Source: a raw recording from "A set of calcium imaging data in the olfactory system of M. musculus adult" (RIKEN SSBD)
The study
In vivo two-photon GCaMP imaging at several levels of the adult mouse olfactory system, comparing activity during nasal airflow (natural breathing, artificial sniffing or continuous flow) and during odors at several dilutions.

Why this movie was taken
It is one trial of a series pairing valeraldehyde or benzaldehyde (both 1:100) with periodic or continuous airflow; another trial has the same caption. The tissue is olfactory bulb, mitral/tufted cells (dendrites in glomeruli, inferred); no structures are labelled. Odor, dilution and periodic airflow (one artificial sniff per 0.6 s) are inferred from file labels, the airflow also from the series' signals. Stimulus times were not recorded; odor onset at about 54 s is inferred from other sampled trials in the series; no offset is given. Both panels show the same 509 x 24 µm strip (0.66 µm per pixel, enlarged 3x). Top: GCaMP fluorescence (gray). Bottom: dF/F against the 47-52 s mean, blurred 4 µm: black no change, red +30%, yellow +80%, white +150% or more, blue -25%, cyan -50%. Frames are 0.106 s apart, each the mean of 3 scans, covering 47.0-68.8 s of a 76 s recording. Motion, bleaching and detector offset are uncorrected, so color can also reflect movement.

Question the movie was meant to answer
Does fluorescence along the strip change around odor delivery or with the sniff rhythm, and if so where, when and in which direction?

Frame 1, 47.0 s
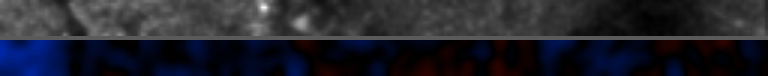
Mitral and tufted cells, the output neurons of the mouse olfactory bulb, each send an apical dendrite into a glomerulus, where sensory axons sharing one odorant receptor release glutamate onto it. Depolarisation and spiking let calcium into these dendrites, and GCaMP reports it with a lag and decay of roughly a tenth to several tenths of a second, depending on the variant. Sniffing drives rhythmic sensory neuron activity even without odor, at least partly through mechanosensation [PMC7378796], so a glomerulus can follow airflow alone, while local interneurons can suppress or retime its output. This trial probes how an air pulse about every 0.6 s and a later odor, valeraldehyde according to the file label, share that pathway.

The bulb is now in its pre-odor state, and its glomeruli are not equally quiet. The dense neuropil at one end of the strip, probably part of a single glomerulus, sits clearly below its own 47-52 s mean, and this deficit stops near an oblique dark gap that may be a vessel or glomerular border. Such a confined dip fits the trough of a sniff-locked calcium cycle, though one frame cannot exclude movement. Elsewhere dF/F is a weak mosaic near zero, mostly noise, including around the few bright spots, perhaps cell bodies or thick dendrites, and in the dim, sparsely labelled zone toward the other end.

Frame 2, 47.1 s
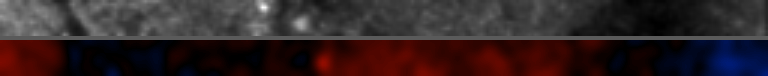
The mitral/tufted dendrites in at least two territories have taken up calcium within about a tenth of a second, which looks like the rising phase of an airflow-driven response, since this precedes the inferred odor onset. The end glomerulus flips from about 12% below to 11% above its mean, and the change again stops at the oblique dark gap, which supports the idea that this neuropil is one functional unit. A longer stretch, from the second bright spot to the edge of the dim zone, rises by about 8-10%. The neuropil between the gap and the bright spots gains only about 2%, so the drive looks graded among glomeruli.

The far end beyond the dim zone drops about 7% below its mean instead. It may follow another phase of the sniff or be under interneuron inhibition; in other work, inhaling clean air alone can phasically suppress some mitral and tufted cells [PMC6597857]. A fall this small could be calcium clearing from ongoing activity, though a slight depth shift is also possible. The bright spots barely move, which argues against large sideways motion. One rise cannot yet establish a rhythm.

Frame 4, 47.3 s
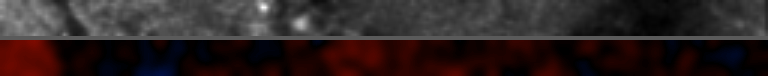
The airflow-driven response crests and then splits into two time courses. At 47.2 s the end glomerulus reaches about +20% and the long stretch beyond the bright spots about +15%. A tenth of a second later the glomerulus still holds about +12%, while most of the long stretch has fallen to about +4%, leaving its strongest remnant near the second bright spot. The glomerulus behaves like dendrites that were driven slightly later or are clearing calcium more slowly. The neuropil between them stays near zero.

The far end's deficit disappears in that same step, as expected if its glomerulus runs in another phase of the sniff. The speed of the fall does not itself require movement: the reference is a mean over ongoing activity, so a drop of about 10% can be the shedding of sniff-driven calcium, and fast indicators such as GCaMP6f decay in roughly 150 ms in other neurons [PMC7378796]. The variant here is unrecorded and a small depth shift remains possible, so a repeat at about 0.6 s is the test that matters.

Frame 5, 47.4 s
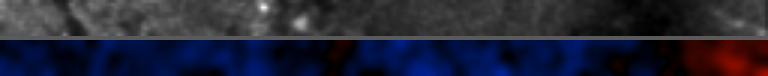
The strip enters the falling half of its airflow cycle. The end glomerulus drops from about +12% to -5% within a tenth of a second, the long stretch falls to about -4 to -7%, and the neuropil before the bright spots slips to about -6%, while the far end beyond the dim zone rises to +10% and its fine bright processes stand out more. Sensory drive probably wanes between air pulses, so most mitral/tufted dendrites lose calcium together, and the far end may belong to a glomerulus tuned to the opposite phase of the sniff.

Movement is the rival explanation, but it now looks weaker. The bright spots and other fine structures stay in place, and other trials of this series in which the air flows continuously show no such rhythm, so neither heartbeat nor the animal's own breathing can be its source. A depth shift caused by the air pulses themselves cannot be excluded. The fall remains about three times larger in the end glomerulus than across the oblique gap, as separate glomerular drive would predict.

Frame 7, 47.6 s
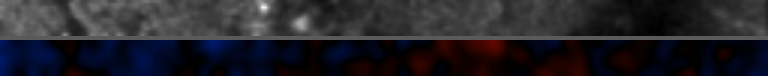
The strip is entering a second rise about half a second after the first, the first hint of a cycle near the 0.6 s sniff period. The end glomerulus first sinks further, to about -18% at 47.5 s, then recovers most of that loss within a tenth of a second while staying slightly below its mean. The long stretch beyond the bright spots swings from below to slightly above its mean, and the far end loses its excess in that same step, repeating the opposition seen at 47.1 s.

Sensory drive locked to airflow would excite dendrites in the long stretch slightly before those of the end glomerulus, and the deepest deficit again stopped at the oblique gap, as a glomerulus-specific signal should. The far end's mirror image could be a glomerulus in the opposite sniff phase or, less likely, an airflow-locked change of depth there.

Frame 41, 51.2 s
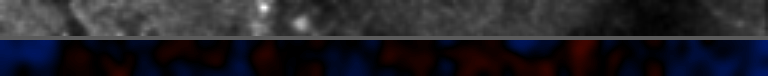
The strip is still in its pre-odor, rhythmic state, and six sniff periods on it is back at nearly the same phase. The end glomerulus is slightly below its mean after its trough, the long stretch is mixed around its mean, and the far end is slightly low. Its troughs near 47.5 and 51.1 s lie 3.6 s apart, and the same sequence recurs: a broad rise, then an earlier fall in the long stretch while the end glomerulus stays high, then a deep glomerular trough.

This timing links the fluctuation to the artificial sniff, and trials of the series with continuous airflow lack it, so the air pulses cause it. Airflow-sensitive sensory axons probably drive these dendrites. The end glomerulus swings most, about 18% either side of its mean, the long stretch about 10% and some 0.04 s earlier, and the neuropil before the bright spots only about 5%. The far end repeatedly brightens as the rest dims, roughly a quarter second out of step. Different glomeruli can prefer different sniff phases, and the fine structures elsewhere hold their positions, so this opposition is probably neural, though a small airflow-locked depth change there is not ruled out.

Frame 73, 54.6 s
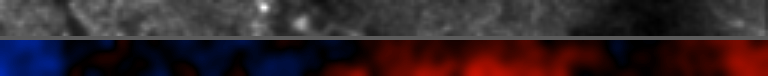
Odor drive has probably just reached part of this strip, because the mitral/tufted dendrites in the long stretch break from their sniff cycle. From 51.2 to 54.5 s the sniff rhythm runs on unchanged, ending with a deep glomerular trough at 54.1 s, a broad rise with the far end dimming, then an earlier fall in the long stretch while the end glomerulus stays high. At 54.6 s the glomerulus drops below its mean as usual, but the long stretch climbs to about +10% on average, with patches near +20%, where one sniff earlier it was about 6-8% below its mean.

The far end is also about +13%, but it normally crests at this phase, so only the long stretch is out of character. Odorant receptors tuned to the stimulus could be exciting dendrites here through their axons, while the end glomerulus and the neuropil before the bright spots show no such gain. The timing fits the inferred onset, but one frame needs persistence across sniffs.

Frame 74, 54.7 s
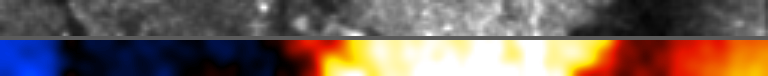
The mitral and tufted dendrites in the long stretch are now strongly excited, almost certainly by the odor. Within a tenth of a second they go from about +10% to about +140%, reaching the display ceiling of +150% in many places, far beyond any sniff cycle so far, and many fine processes brighten while the bright spots stay in place. Movement cannot plausibly explain this. Near-synchronous glutamate release from sensory axons, followed by dendritic spiking, would.

The response ends sharply near the second bright spot and at the dim zone. The stretch spans roughly 190 µm, whereas mouse glomeruli have a median effective diameter near 78 µm [PMC12686850], so it probably holds two or more neighbouring glomeruli that share this odor. The far end rises less, to about +50%, perhaps as a weaker responder, while the faint rise in the dim zone may be light from out-of-focus dendrites.

The end glomerulus falls to about -20%, its usual trough depth about 0.6 s after the one at 54.1 s, so this is not evidence of odor-driven inhibition. The neuropil beside it has not yet risen, so the first wave of drive is selective.

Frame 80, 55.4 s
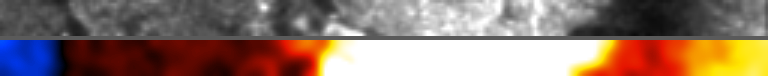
The odor now drives the bulb in sniff-paced waves rather than one sustained step. Calcium in the long stretch reaches or exceeds +150% almost throughout by 54.8 s, eases slightly by 55.3 s and rebounds at 55.4 s, about one sniff after the first surge. Each air pulse probably delivers fresh odorant before the dendrites and GCaMP have cleared the previous calcium, so the response rides on a raised plateau; the display ceiling hides its true swing. The far end peaks near +110% at 55.0 s, falls to about +45% by 55.3 s and climbs again in step with the long stretch. Its pre-odor opposition to that stretch is gone, supporting a genuine, weaker odor response.

The neuropil before the bright spots starts to rise at 54.9-55.0 s, later than the long stretch, reaches about +17% at 55.2 s and stays positive. The rise extends evenly to the oblique gap instead of fading away from the long stretch, so a modest, slower odor drive explains it better than scattered light. The end glomerulus keeps cycling, but its crest at 55.1 s reaches only about +5%, against +18% before odor, and another deep trough follows. Its smaller crest hints at lateral inhibition by interneurons, but one cycle cannot establish that.

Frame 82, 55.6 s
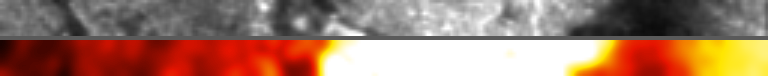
The bulb runs two programmes side by side: the odor holds the long stretch's mitral/tufted dendrites at high calcium while the end glomerulus keeps its sniff cycle. That glomerulus climbs from roughly -20% to its mean by 55.5 s and about +11% by 55.6 s, some 0.5-0.6 s after its last crest. Its recovery shows that strong excitation of a neighbour is not clamping it down, which weakens my hint of lateral inhibition, though its peak may not be reached yet. A rise of this size in two tenths of a second matches its pre-odor, airflow-driven upstroke.

The neuropil between the gap and the bright spots rises with it, to about +20-25%, above its level one sniff earlier. A slow, modest odor drive that builds across sniffs would produce this.

The far end peaks near +100% at 55.5 s and is already easing, so it follows the odor-driven wave ahead of the end glomerulus. The long stretch stays above the display ceiling except for tiny specks, so its own phase is hidden.

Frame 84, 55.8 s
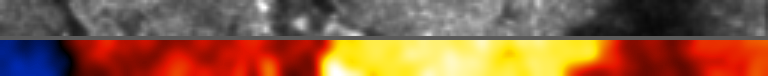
The long stretch's mitral/tufted dendrites are now clearing calcium between odor pulses, which exposes the sniff swing that the display ceiling had hidden. From above +150% they fall, unevenly at 55.7 s and then almost throughout, to about +80-130%, so the plateau persists but ebbs. This is probably the gap between air pulses, when glutamate release wanes. The far end drops too, from roughly +90% to +35%, consistent with a weaker response in step.

The end glomerulus has already turned by 55.7 s and falls to about -13%, ending at the oblique gap. Its crest of about +11% again stayed below the +18% reached before odor, which restores some weight to lateral inhibition. In other work, mitral/tufted glomeruli are suppressed more strongly as excitation elsewhere in the field grows [PMC11908152].

The neuropil between the gap and the bright spots holds near +20-30% as both neighbours fall. That weakens spillover or shared movement as its main cause and favours its own slower, modest odor drive.

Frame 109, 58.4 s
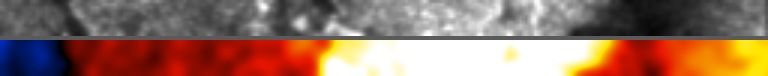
About four seconds after onset, the odor still drives the long stretch's mitral/tufted dendrites, but they clear more calcium between air pulses than at first. Their crests still meet the display ceiling. The troughs deepened quickly, from almost none at 55.3 s to about +100% at 55.8 s and +85% at 56.4 s, and then held near +75-95% through 58.2 s. The early plateau therefore gave way to distinct sniff waves within about two sniffs. Rapid receptor adaptation or recruited inhibition late in each sniff could do this. The far end swings in step, from about +85% to +15%, so its weaker response has become mostly phasic.

The end glomerulus bottoms out about 0.1 s later, near -26%, and its crest at 58.0 s only just passes its mean. Its sniff cycle therefore survives around a level about 10% lower, which fits sustained lateral inhibition. A continuous-airflow valeraldehyde trial of this series shows a similar fall here without the sniff rhythm, so a change in sniff-locked movement is not needed.

The neuropil between the gap and the bright spots stays near +15-27%, highest as the long stretch ebbs. That supports a modest, delayed odor response more than spillover light.

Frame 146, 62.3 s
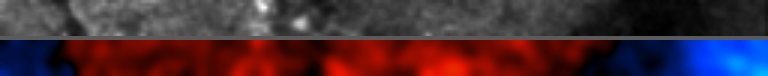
The long stretch's mitral/tufted dendrites have lost their odor plateau, so the odor has probably ended. Sniff waves continue with troughs near +75-85% until a last full crest at 60.2-60.4 s; calcium then drains to about +55% at 60.7 s, +22% at 61.0 s and baseline by 61.2 s. The sniff response does not vanish: a crest of about +14% at 61.6 s, followed by a trough near -7%, is about the size of the pre-odor cycle. At 62.2 s the next air pulse lifts the stretch to about +45%, clearly more than before odor, and it drains to about +17% by 62.4 s. Residual odorant or a more responsive circuit could explain this.

The end glomerulus crests at about +10% from 61.0 s, just as the plateau collapses, whereas its crests only just passed its mean during odor. Its trough stays near -20%. This recovery favours release from lateral inhibition over bleaching.

The far end falls below baseline by 60.8 s and settles at about -25 to -33%, with a much smaller swing. Both other valeraldehyde trials I could compare show the same undershoot, one of them without sniff pulses, while benzaldehyde trials show almost none, so lasting inhibition or reduced baseline firing explains it better than drift. The neuropil between the gap and bright spots decays slowly from about +25% to +10%, even at the long stretch's trough, so spillover cannot sustain it.

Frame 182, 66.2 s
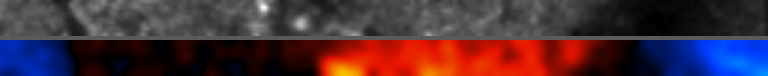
The long stretch's mitral/tufted dendrites have rebuilt a strong sniff-paced response. Successive crests climb from about +50% at 62.2 s to +76%, +84% and +93% by 64.0 s and then level off near +90-96%, while troughs rise from near zero to about +20%; the latest crest is at 65.8 s, the latest trough at 66.1 s, and calcium is refilling at 66.2 s. The air pulses pace these bursts, since a valeraldehyde trial with continuous airflow shows only a slow, steady rise to about +25%. Odor history matters too, since benzaldehyde trials with the same pulses are left with far smaller swings. Recovery from receptor adaptation or inhibition could restore the drive, with lingering odorant still carried in by each pulse or with airflow acting on sensitised dendrites. A process at the stretch's border is now bright even in troughs; it had been near baseline around 61.2-62 s, which looks like renewed activity more than a focus shift.

The end glomerulus swings from about -20% to +12% nearly in step, which supports its release from suppression. The neuropil between the gap and the bright spots has drained to a mean near +5%, as slow clearance of a modest odor response would predict, and cycles weakly with the sniff. The far end stays at about -22 to -34%, and its small swing now follows the long stretch instead of opposing it.

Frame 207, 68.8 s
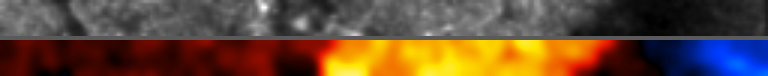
The long stretch's mitral/tufted dendrites are still responding in sniff-paced bursts, without rebuilding the odor plateau, and the bursts are beginning to shrink. Calcium crests slip from about +90% at 66.4 s to about +75% at 68.7 s, and troughs from about +19% to +11% at 68.5 s. Each air pulse still renews the drive, but its slow decline would suit lingering odorant washing out or a circuit settling after the odor. The unknown odor offset leaves the choice open.

The end glomerulus now nearly shares this rhythm, reaching about -23% at 68.5 s and about +8% at the end, roughly 0.02 s behind the long stretch. It lagged by about 0.04 s before odor and 0.1 s during it, while its own timing relative to the air pulses hardly changed. The long stretch shifted instead, responding earlier while odor was present. Common airflow drive fits both regions now. The neuropil between the gap and the bright spots cycles weakly, from about +10% to baseline. The far end stays below its mean, at about -21 to -29%, and is creeping back, as slowly lifting inhibition or reduced firing would allow, though slow drift could contribute.

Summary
Odorant receptor axons release glutamate onto the dendrites of mitral/tufted cells, where calcium entry raises GCaMP fluorescence. From 47 to 54.5 s the strip cycled at the 0.6 s sniff period: about 18% either side of the mean in the end glomerulus, 10% and some 0.04 s earlier in the long stretch beyond the bright spots, and out of step at the far end. Trials of the series with continuous airflow lack this rhythm, so the air pulses cause it. At 54.6-54.8 s dendrites in the long stretch jumped to +150% or more, almost certainly odor-driven. The far end responded more weakly, and the neuropil before the bright spots rose modestly and later. Sniff-paced waves rode on this plateau, with troughs that deepened within about two sniffs and then held, as expected if receptors adapt quickly or inhibition is recruited. The end glomerulus kept cycling around a level about 10% lower.

The plateau collapsed between about 60.5 and 61.2 s, probably near odor offset. For about a second sniff responses were no larger than before odor; from 62.2 s they grew, levelled near +95% by 64-66 s, and slipped to about +75% by 68.7 s. The far end stayed below baseline.

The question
The movie answers most of this. Fluorescence clearly rises at the inferred odor onset: the 54.7 s frame shows strong excitation in the long stretch and a weaker rise at the far end, and 58.4 s shows it sustained while the end glomerulus lies below its mean. Sniff-period modulation is clear before, during and after odor; it is largest during and after odor in the long stretch. Before odor (47.0 and 47.6 s) it is small, but its dependence on pulsed airflow and the steady position of fine structures make a mainly neural origin likely, without excluding a small airflow-locked depth shift. Decreases in the end glomerulus during odor and at the far end afterward recur in the other valeraldehyde trials compared, but inhibition is unproven. Without recorded stimulus times the odor offset remains an inference, and the odor's identity rests on the file label.

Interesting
1. A brief lull, then enhanced sniff responses. The long stretch gives only a crest of about +14% near 61.6 s, then responds to each air pulse far more strongly than before odor. A second valeraldehyde trial with pulsed air repeats this; one with continuous air shows only a slow rise to about +25%, and benzaldehyde trials keep much smaller swings. Post-odor inhibition or adaptation followed by a sensitised circuit, or lingering odorant, could explain it. I am confident of the pattern, less of the cause. A photoionisation detector, clean-air trials and imaging of sensory axon terminals would separate these.

2. The end glomerulus peaks lower during odor, then recovers. Lateral inhibition and its release is plausible, with moderate confidence, since a trial without sniff pulses shows a similar dip and other work finds suppression scaling with excitation across glomeruli [PMC11908152]. Its lag behind the long stretch goes from about 0.04 to 0.1 to 0.02 s because the long stretch responds earlier during odor. A calcium-insensitive red marker and local GABA receptor blockade would test the inhibition.

3. The far end reverses from crests of about +80% to about -25 to -33%, with only a small swing that now follows the long stretch. It does so in all three valeraldehyde trials compared, pulsed or continuous, and hardly at all with benzaldehyde, which favours lasting inhibition or reduced baseline firing over drift, with moderate confidence. Longer recovery and volumetric imaging would help.

